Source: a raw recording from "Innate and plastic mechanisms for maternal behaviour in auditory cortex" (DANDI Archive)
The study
Isolated mouse pups emit ultrasonic distress calls, and virgin females can learn to retrieve them while co-housed with a mother and litter. The authors image calcium in excitatory or inhibitory auditory cortex neurons of female mice during tones, recorded pup calls and calls made faster or slower, to ask how much sensitivity to calls is innate and how experience and oxytocin shape it.

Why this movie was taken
It is one of many recordings across animals and sounds, not chosen for what it shows, and may be uneventful. Mouse EV27 (C57BL/6), a pup-experienced, co-housed virgin female; left auditory cortex in vivo, two-photon. One grey panel: a calcium indicator (type not recorded) in excitatory neurons, brighter as calcium rises with firing. Pup calls with changed inter-syllable intervals were played, but sound times are not stored, so changes cannot be tied to a sound. 232 frames, about 0.26 s apart, 0 to 59.14 s, an excerpt (raw frames 135-368 of 2020). Running mean of 3 frames (0.8 s), slight smoothing, fixed contrast, gamma 0.7, enlarged 1.5-fold; motion and bleaching uncorrected. Scale not recorded; orientation may be rotated or mirrored.

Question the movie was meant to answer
How does the activity of excitatory auditory cortex neurons in an experienced female depend on the tempo of pup calls?

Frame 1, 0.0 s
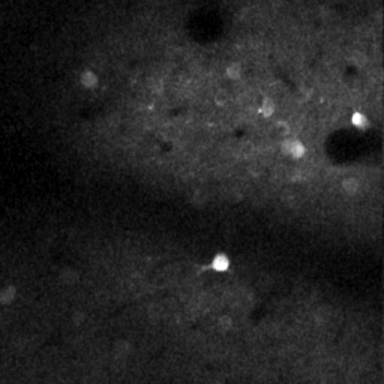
Excitatory neurons of the left auditory cortex sit here in a mesh of their own dendrites and axons, and their calcium indicator turns firing into light: spikes open voltage-gated calcium channels, calcium enters the soma within milliseconds, and pumps and buffers clear it over roughly a second or less, the indicator lagging behind. Pup calls reach these cells through thalamic and recurrent cortical input, shaped by local inhibition that is unlabelled here. The experiment asks whether neurons in this co-housed female respond only near the natural call rhythm or across altered intervals as well.

At the start, most labelled somata are barely brighter than the diffuse neuropil, as expected of sparsely firing cortex. A few show a ring with a dim centre, the usual pattern when indicator stays out of the nucleus. Two somata are far brighter, one with a proximal process visible and one beside a round dark profile, probably a blood vessel. Their filled look could mean high calcium, but also heavy expression or nuclear indicator in a compromised cell; a single frame cannot separate these, and only fluctuation will. The broad dark band is probably the shadow of an overlying vessel, so dimness there need not mean silence.

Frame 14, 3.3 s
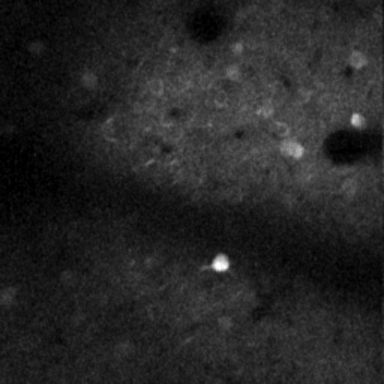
Several excitatory neurons are probably clearing calcium from bouts that began before the recording opened, while others start to rise. The soma beside the large vessel loses about 40% of its signal, and the pale outlying soma and the one with the bright spot also fade.

Fresh rises cluster from about 1 s. Neurites flare at 1.5 to 2 s, a dim soma at the outermost margin emerges by 2 s, and the soma near the upper edge begins a slow climb. The neuropil brightens by several percent around 1.5 s and falls back, as if many axons and dendrites were engaged together. Breathing or movement could add small focus changes to the finest neurites, but ring-shaped resting cells and capillary-like profiles keep their places and outlines, so a depth shift is unlikely to be the main cause.

The brightest soma declines only about a tenth, which fits heavy expression or a sustained calcium load. Whether any rise was driven by a call is unknown.

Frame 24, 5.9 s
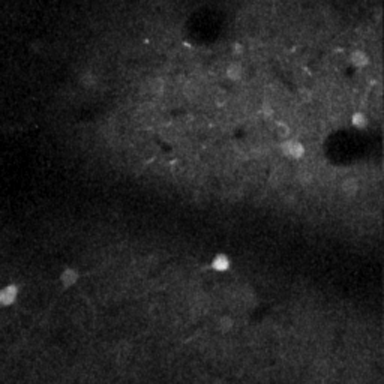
Three excitatory neurons have fired in turn, the first clear somatic bouts here. A small soma beside the round vessel nearly triples in signal by 3.8 s and loses half the gain in about 1.3 s, a quick rise and slower clearance typical of a calcium transient. The neuropil rises by several percent at the same moment, so many fine axons and dendrites were probably engaged too.

Beyond the vessel shadow, the soma at the tissue edge stays faint until 4.9 s, then climbs about fourfold by 5.6 to 5.9 s. Its neighbour rises only at 5.9 s, when fine processes also show, as if spikes had carried calcium into proximal dendrites. The staggered onsets suggest separate drive or thresholds rather than one synchronous volley; whether a call triggered any of them is unknown.

Across the shadow, neurite segments flare and dim at fixed places on the same timescale. The resting ring-shaped cells and capillary-like profiles do not change with them, so calcium explains these flares better than drift.

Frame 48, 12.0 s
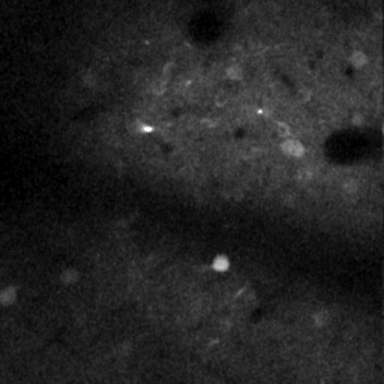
The two neurons beyond the vessel shadow are relaxing from their calcium rise, with small renewed pushes on the way. The edge cell loses about half its gain by 8 s, climbs again to about 9.7 s and then falls. Its neighbour peaks near 6.4 s, gets a slight second rise near 8.7 s and declines slowly, as expected if a few more spikes interrupt clearance.

Across the shadow, the strongest activity is in neurites. A compact spot much smaller than a soma, close to a dim soma, rises threefold from 8.2 to 9.5 s and is still well above baseline at 12.0 s. A more intense, elongated one starts near 11.2 s and is still climbing, with fine processes lighting around it, and a weaker flare at 6.9 s fades within about two seconds. These may be dendrites or axons cut across, carrying local or propagated spikes, with no nearby soma brightening comparably.

The soma beside the large vessel loses more than half its signal while resting cells and capillary-like profiles stay unchanged, so it is probably clearing calcium without new spikes.

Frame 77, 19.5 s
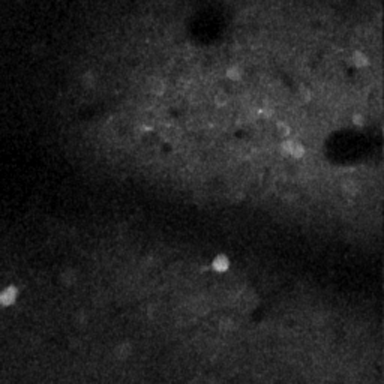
Several excitatory neurons fire within about two seconds of each other. The soma beside the large vessel is barely visible until 13.3 s, rises in two steps to a peak near 15.9 s and fades through 19.5 s. The brightest neuron nearly doubles its signal between 14.8 and 16.4 s and then falls back, so it is responsive and not merely a heavy expresser, as I first favoured. The pale outlying soma peaks near 15.1 s, and the compact spot flares again by 16.4 s. Such clustering suggests partly shared drive, with each cell reaching threshold at its own time.

The edge neuron beyond the vessel shadow then fires a separate, stronger bout: from near baseline it rises about fivefold between 17.2 and 18.7 s. Its neighbour, which rose shortly after it before, stays dim, so the two need not share drive. Fine processes around the edge cell and across the shadow light near 18.2 s and vanish by 19.5 s, probably as thin neurites clear calcium quickly.

The elongated neurite peaks near 12.8 s and decays over about six seconds. None of these events can be assigned to a call tempo.

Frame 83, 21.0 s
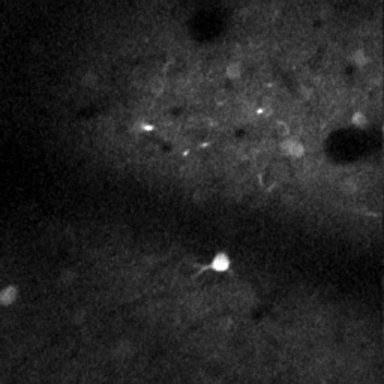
The brightest excitatory neuron is firing on top of its already raised baseline. Its soma nearly doubles in signal from 19.5 to 21.0 s while a branched proximal dendrite becomes visible beside it, as spikes invading the dendrites would produce. The edge neuron fades meanwhile, consistent with clearance after its last bout.

Across the shadow, the compact spot brightens first, by about 20.2 to 20.5 s, and eases by 21.0 s; the elongated neurite surges only after 20.5 s. Two small neurite spots, a curved process and a distant fibre appear from about 20.2 to 20.7 s, and the soma beside the large vessel begins to brighten too.

The ring-shaped cell and the capillary-like profiles look the same before and during these changes, so a change of depth is an unlikely cause. More probably one subset of neurons and neurites was recruited within about a second, perhaps by common input. The edge neuron does not join, so the event is selective, and whether sound drove it is unknown.

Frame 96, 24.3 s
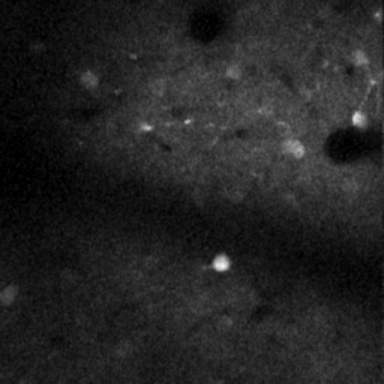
The excitatory neuron beside the large vessel has fired in two pulses. Its soma rises to about 22 s, slips back, then climbs to a higher level by 24.3 s, when a thin process leading from it to a branch point lights up. Spikes carrying calcium into a dendrite explain this well; a bright spot appears at the nearby tissue margin at the same time, perhaps another part of the same arbor.

Other cells fire on their own schedule. The soma near the upper edge brightens by about 22.8 s, the pale outlying soma roughly doubles by 24.1 s, a spot at the far side of the labelled group flares near 23.0 s, and a beaded neurite row follows near 24.1 s. Resting cells and capillary-like profiles do not change with these events, which points to calcium rather than a drifting plane.

Beyond the vessel shadow, the brightest neuron dims and its branched dendrite shrinks to a stub, while the edge neuron keeps fading. The elongated neurite declines gradually and the compact spot is nearly gone by 23.3 s. All fit calcium clearance after firing.

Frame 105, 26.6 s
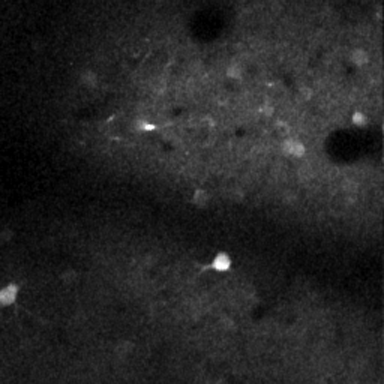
A small group of excitatory neurons is recruited together, beyond the vessel shadow and across it. The edge neuron dims to about 25.3 s, then rises about threefold by 26.6 s as fine processes appear around it, fitting spikes carrying calcium into proximal dendrites. The brightest neuron climbs by more than a third from about 25.5 s and its dendrite lengthens again. The elongated neurite doubles within about a second, and a faint soma at the shadow's margin emerges with new fibre segments from 25.9 s. Shared drive, perhaps sound, could recruit them all.

Resting ring-shaped cells and capillary-like profiles look unchanged across this second, so the new structures were probably lit by calcium rather than brought in by a depth shift. The brightest neuron and elongated neurite also rose together near 20.5 s, which hints at common input, but the neurite rose without that neuron near 12 s, so the link is not fixed.

The soma beside the large vessel dims gradually and its process disappears, consistent with calcium clearance.

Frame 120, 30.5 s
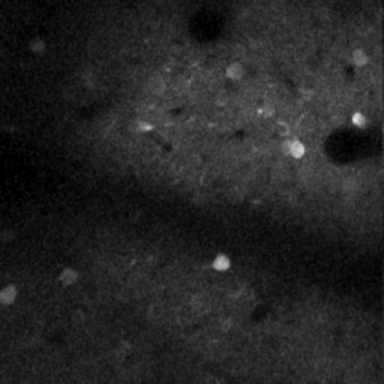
Excitatory neurons fire at separate moments here, with three clear somatic onsets. The soma beside the large vessel more than doubles between 28.2 and 29.2 s and its process shows at the peak, as expected if a burst of spikes reached the dendrite. The dim soma at the outermost margin emerges to a peak near 29.2 s, and short neurites flare near 28.2 to 28.7 s. The right-hand cell of a touching pair near the large vessel brightens modestly from 28.7 s and sharply by 30.5 s, while its partner does not.

Beyond the vessel shadow, the edge neuron's neighbour stays faint through 29.7 s and is clearly brighter by 30.5 s. The edge neuron itself keeps dimming, losing half its gain in about two seconds, so this is more evidence that the two cells can fire independently.

The elongated neurite and the brightest neuron decline together, as calcium clears after their joint rise. The soma at the shadow's margin fades as well. Resting cells and capillary-like profiles stay as they were, so no change of depth is needed to explain these events.

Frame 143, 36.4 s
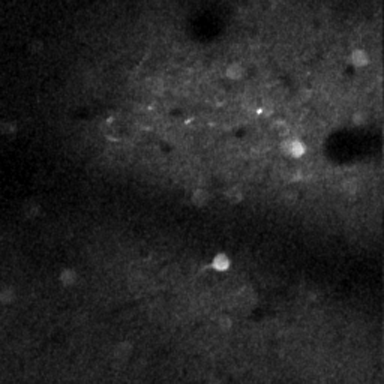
The edge neuron's neighbour has completed a firing bout. Its soma reaches about five times its resting signal near 31.2 s as several thin dendrites light up around it, then the dendrites vanish by 32.5 s while the soma dims more slowly, losing half its gain in about two seconds. Thin dendrites generally clear calcium faster than somata because they have more membrane per volume. The edge neuron continues to fade.

The right-hand cell of the touching pair peaks at the same time, near 31 s, dims, and has a smaller second rise near 33.3 s. The spot beside a dim soma and a beaded neurite flare near 31.5 s too, so this was a partly shared event.

The soma beside the large vessel falls to near background, consistent with calcium clearance. By 36.4 s another group rises: the brightest neuron with a longer process, the pair cell, the spot beside the dim soma, faint somata at the shadow's margin and curved neurites. Resting cells and capillary-like profiles have not changed, so this joint rise is more likely firing than a depth shift.

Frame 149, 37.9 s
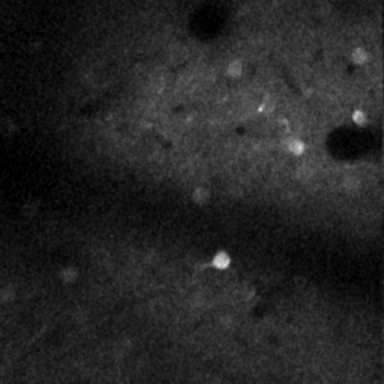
The excitatory neuron beside the large vessel has fired another bout, joining late the group that rose near 36.4 s. Its soma is flat until 36.6 s, more than doubles by 37.6 s and eases slightly at the end, as expected if calcium entered with a short burst of spikes and clearance is just starting. The brightest neuron keeps climbing until 37.4 s and then turns down, the spot beside the dim soma peaks near 36.9 s, and the right-hand cell of the touching pair already declines. These cells therefore peak at different times within about a second, which suggests loosely shared drive rather than one volley. The neighbouring soma near the upper edge dims slightly.

From about 37.5 s the tissue begins to slide, capillary-like profiles lengthen, and a hooked process emerges above the touching pair. Most of the vessel-side soma's rise comes before that, but the last changes, including the stretching of the spot, mix calcium with movement. Beyond the vessel shadow, the edge neuron and its neighbour stay dim, so there is no sign of a population-wide response.

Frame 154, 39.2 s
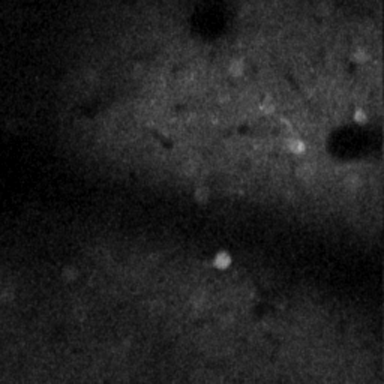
No neuron shows a convincing new firing bout here, and the brain is now clearly moving beneath the imaging plane. The whole field has shifted by roughly a fifth of a soma's width by 39.2 s, capillary-like profiles lengthen, and the neuropil and resting somata dim modestly, by at most about 15%.

The soma beside the large vessel and the brightest neuron beyond the vessel shadow each lose about 40% from 37.9 to 39.2 s, and the latter's process shrinks to almost nothing. That is more than the resting cells lose, so pumps and buffers clearing calcium after their recent rise probably account for much of the fall, with lost focus adding to it. The soma near the upper edge and the right-hand cell of the touching pair lose about a quarter, so for them the two causes cannot be separated.

The spot beside the dim soma loses most of its brightness while that soma becomes a clearer ring, and the hooked process above the touching pair becomes a longer, straighter segment; a change of section contributes there. The edge neuron and its neighbour stay dim, with no sign of a shared call response.

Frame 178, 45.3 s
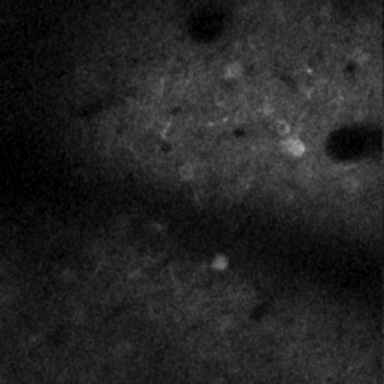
Most excitatory neurons are quiet while the brain completes a slow movement. The tissue is furthest displaced near 40 s, by about a quarter of a soma's width, and has mostly returned by 43.5 s. Meanwhile the neuropil and resting somata are dimmer than usual, and a ring-shaped soma appears near the shadow from about 39.8 s, probably a cell newly cut by the plane. The soma beside the large vessel fades steadily and is almost lost by 43.3 s, and the brightest neuron declines as smoothly, both consistent with calcium clearing without new spikes.

The touching pair's dimmer left-hand partner fills out again from about 42.2 s as the tissue returns, so refocusing explains it. The right-hand cell stays level until 45.1 s and is a little brighter at 45.3 s, possibly the start of firing. The process above them closes into a small ring, so what I called a hooked process may be the rim of a small cell.

A spot near the far upper border rises from about 41 s to a peak at 43.0 s and loses half its gain in about 1.3 s, probably calcium in a neurite. Nothing suggests a shared call response.

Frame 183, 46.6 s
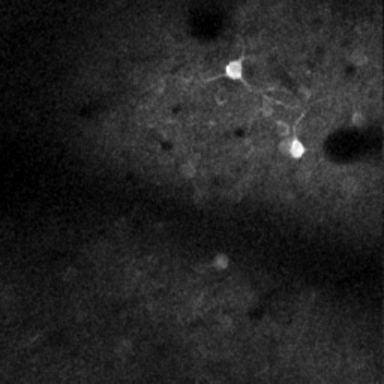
Two excitatory neurons have fired strongly in close succession, the clearest activity so far. The right-hand cell of the touching pair brightens first, by 45.6 s, and nears its peak around 46.1 s; the soma below the round vessel starts by 45.8 s, climbs steeply to 46.3 s and remains bright. Each probably fired a burst, with spikes invading the dendrites and opening calcium channels there: one process lights up from the first cell, and several, one of them branched, from the second.

Some neurites and small rings still change with drift, but both somata were already visible in place, while the touching partner and the formerly brightest neuron beyond the shadow do not rise. That makes depth shift alone unlikely. The pair's brightening at 45.3 s may therefore have included the start of this burst.

Common input, perhaps sound-driven, could recruit both cells with different delays. Their neighbouring dendrites do not show a synaptic connection, and no call tempo can be assigned.

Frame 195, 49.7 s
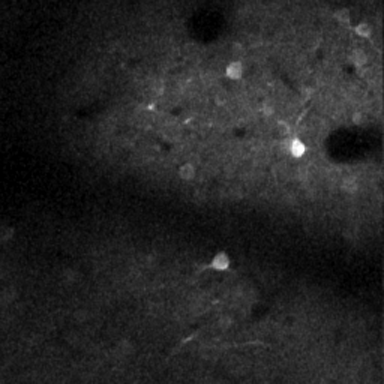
The two neurons that fired together are now diverging as a wider wave of firing begins. The soma below the round vessel loses its fine dendrites by about 47.6 s and then dims, with half its gain gone in about two seconds. This fits calcium clearing first from thin branches, then from the larger soma. The right-hand cell of the touching pair dims until 47.6 s, has a small rise near 48.4 s, then climbs steeply from 49.2 s with its dendrite relit. It has fired again without its former companion, so any drive they shared did not keep them synchronized.

Other cells join from about 48.5 s. The brightest neuron beyond the vessel shadow doubles by 49.4 s as its process returns, and fibres light below it. Bright neurite spots flare across the shadow, and a soma with a process near the far upper edge rises steeply by 49.7 s. Resting ring-shaped cells and capillary-like profiles stay unchanged, so these are more likely scattered neurons being recruited within a second or so than a depth shift. Whether a sound drove them is unknown.

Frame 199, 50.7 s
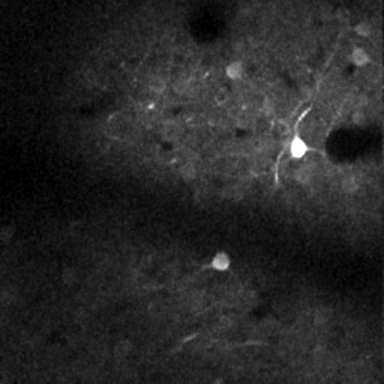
Much of the imaged network is joining a surge of activity, led by the right-hand neuron of the touching pair. Its soma climbs steeply to 49.9 s and stays at the display limit, so its true peak is hidden. Calcium then rises across its arbor: the proximal ascending dendrite brightens first, a descending one and another toward the large vessel follow by 50.2 s, and a longer ascending process is clear by 50.7 s, though that process may not belong to this cell. Back-propagating spikes cross dendrites in milliseconds, so this sequence probably reflects calcium building up over repeated spikes, blurred by frame averaging, rather than a slow wave.

The burst is not isolated. The soma near the upper edge, beside a small dark profile, brightens strongly, pale somata near the active cell rise, and neurites appear across the tissue while the neuropil on this side of the shadow brightens by roughly a tenth. Many neurons and axons firing together would do this. The far-corner soma is already clearing, and the soma below the round vessel does not rejoin, so recruitment is broad but not universal. Common input, sound or a spontaneous network event could cause it.

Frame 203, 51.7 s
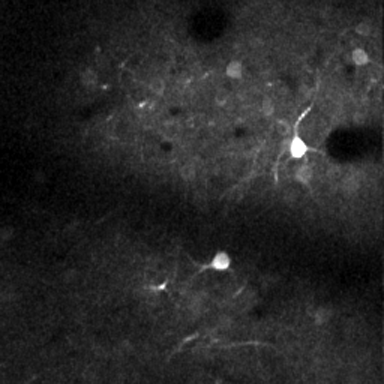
The surge now spreads to neurons beyond the vessel shadow. The brightest neuron climbs by half from 50.7 to 51.7 s as its process shows a fork, and a branched neurite near it, silent until 50.9 s, becomes intensely bright. Long fibres strengthen, and the neuropil there rises about a second later than on the other side. Across the shadow, the pale outlying soma, a pale soma below the active cell and many oblique neurites brighten too. From about 49 to 51 s, roughly 18 separate places began to rise, more than would be expected if cells fired independently. Strong recurrent or common input could recruit such a group; a sound trigger is possible but unrecorded.

The leading neuron of the touching pair is probably near the end of its burst. The descending dendrite dims by 51.7 s and the long ascending process loses its far portion, while the soma stays at the display limit, so a fall there would be hidden. Faster clearance from thin dendrites fits. The capillary-like profiles and the small ring keep their outlines beneath the bright neurites, so a depth shift does not explain the widespread brightening.

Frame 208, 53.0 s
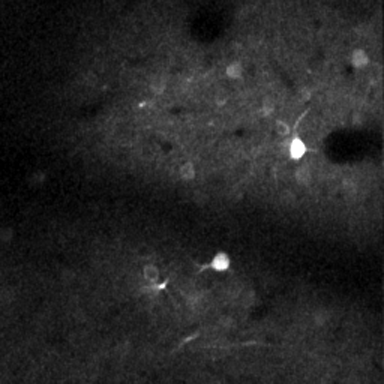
The surge is ending near the touching pair while late recruits peak beyond the vessel shadow. The leading neuron's descending dendrite fades almost to background by about 52.5 s, its lateral and ascending dendrites dim through 53.0 s, and the oblique neurites nearby vanish, as thin branches clear calcium first. Its soma stays at the display limit over almost the same area, so it still holds high calcium, but its own decline, or any continued firing, is hidden. The neuropil around it returns to its usual level.

Beside the bright branched neurite, a ring-shaped soma emerges from about 52.0 s, nearly triples in signal by 52.7 s and starts to fade. Its dim centre is expected where indicator stays out of the nucleus, and its rise during the surge suggests late firing rather than a resting cell entering the plane. The neurite's fork peaks at nearly the same time, so the two may be one cell, but no continuity shows it. The brightest neuron's soma holds its level while its fork dims, again as if thin processes cleared first. Resting cells and capillary-like profiles remain in place.

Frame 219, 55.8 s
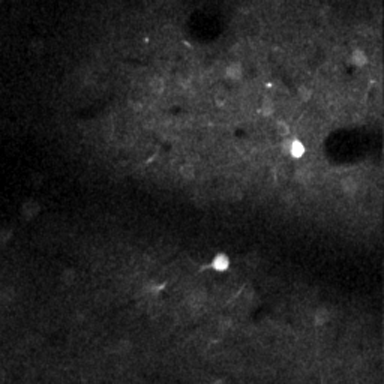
The leading neuron of the touching pair is slowly losing calcium, although the centre of its soma still reaches the display limit about six seconds after it first did so. The saturated core shrinks by about a third and the dimmer rim around it also falls, while the ascending dendrite fades to almost nothing and the lateral stub disappears. After its bout near 46 s the same soma began to dim at once, so this slower decline suggests repeated firing or a heavier calcium load.

A descending process relights briefly, peaking near 55.3 s while the ascending one dims. Resting cells and capillary-like profiles are unchanged, so refocusing is not the obvious reason: local dendritic input, renewed spikes masked by the saturated soma, or a crossing fibre of another cell are all possible.

The surge has passed elsewhere. The ring-shaped soma beside the branched neurite is lost by about 53.8 s and the neurite's fork dims later, as calcium clears. From about 55 s a compact spot in the upper group brightens strongly and fine neurites near the round vessel emerge, so a few new local calcium events are beginning.

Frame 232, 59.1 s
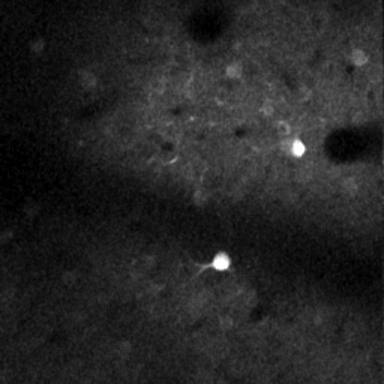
The neuron at the shadow's margin has probably fired briefly. Its soma more than doubles from about 55.8 to 56.8 s with a short process, then fades gradually through 59.1 s, a rapid rise and slower decline that fits calcium entry and clearance. The dim outermost soma rises over the same second and the pale outlying soma by 57.3 s, while spots near the round vessel peak near 56.6 s. Resting cells and capillary-like profiles do not change, so these are probably a small co-active group rather than cells brought in by a depth shift.

Beyond the vessel shadow, the brightest neuron brightens slightly from about 57.3 s as its forked process lengthens, consistent with renewed firing, while the branched neurite nearby vanishes by 58.1 s.

The leading neuron of the touching pair still reaches the display limit about nine seconds after first doing so, but over a core that has shrunk to about 40% of its peak area, with its main dendrites dark. Its calcium is therefore falling, slowly; continued firing could be prolonging it. This group is much smaller than the surge near 50 s, and no call tempo can be assigned.

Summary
Excitatory auditory cortex neurons fire when thalamic and recurrent input overcomes local inhibition. Spikes then admit calcium quickly, and pumps and buffers clear it more slowly. Most neurons here fired in distinct bouts lasting a few seconds, each with a quick rise and a slower fall. The edge neuron beyond the vessel shadow fired near 5, 18 and 26 s; its neighbour near 6 and 31 s; the neuron beside the large vessel near 15.9, 22 to 24, 29 and 37.6 s; and the brightest neuron repeatedly, near 16, 21, 26.5 and 37 s and again from 48.5 s.

At 45.6 to 46.6 s the right-hand cell of the touching pair and the soma below the round vessel fired in close succession with their dendrites. The largest event followed from about 48.5 to 53 s: the pair cell fired again, and many somata and neurites on both sides of the shadow rose with a neuropil brightening of roughly a tenth, first near the pair and then beyond the shadow. The one clear tissue movement came from about 37.5 to 43.5 s and dims signals then. Elsewhere resting cells and capillary-like profiles stay in place, so most appearing neurites and somata are better read as calcium than as depth shifts.

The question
The movie does not answer it. It shows that excitatory neurons in this experienced female fire in bouts, sometimes in small groups and once in a broad surge. Sound times and intervals are not stored, and onsets across the field showed no significant regular rhythm, so no event can be tied to a call or its tempo. A similar surge, with the same pair cell and the same soma below the round vessel rising in the same order, occurs in a recording of this field during pure tones, so such events are not specific to pup calls and may be spontaneous. An answer needs stimulus timestamps, repeated trials and a comparison with inexperienced females.

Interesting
1. A surge at about 49 to 51 s recruited roughly 18 separate sites within two seconds, more than expected from independently timed activity. Individual sounds typically drive high firing rates in under 5% of auditory cortex neurons in awake rats [PMC2214813], so a broad event could be network-generated or linked to arousal rather than a sound response. I am confident of the synchrony, unsure of the cause. Stimulus timestamps, silent periods and pupil or movement tracking would test it.

2. The pair cell kept high somatic calcium for about nine seconds after 49.9 s while its dendrites went dark, though the saturated core shrank to about 40% of its peak area. Continued firing or slow clearance of a heavy load could explain this. Lasting calcium overload is less likely, because in the tone recording the same cell reaches similar levels repeatedly and recovers. In mice trained on sounds, a small set of layer 2/3 neurons gives prolonged bursts to the learned sound [PMC7459331]; whether this cell is of that kind is a guess. Targeted electrical recording with unsaturated imaging would help.

3. Small neurite spots brightened repeatedly at fixed places, notably near 9, 12, 21, 27 and 31 s, often without a comparably bright soma nearby. They could be local dendritic events, or dendrites and axons of neurons outside the plane. I am confident that these are mostly calcium events, but not of their origin. Volumetric imaging to trace each neurite to its soma, followed by NMDA receptor blockade, would separate these.

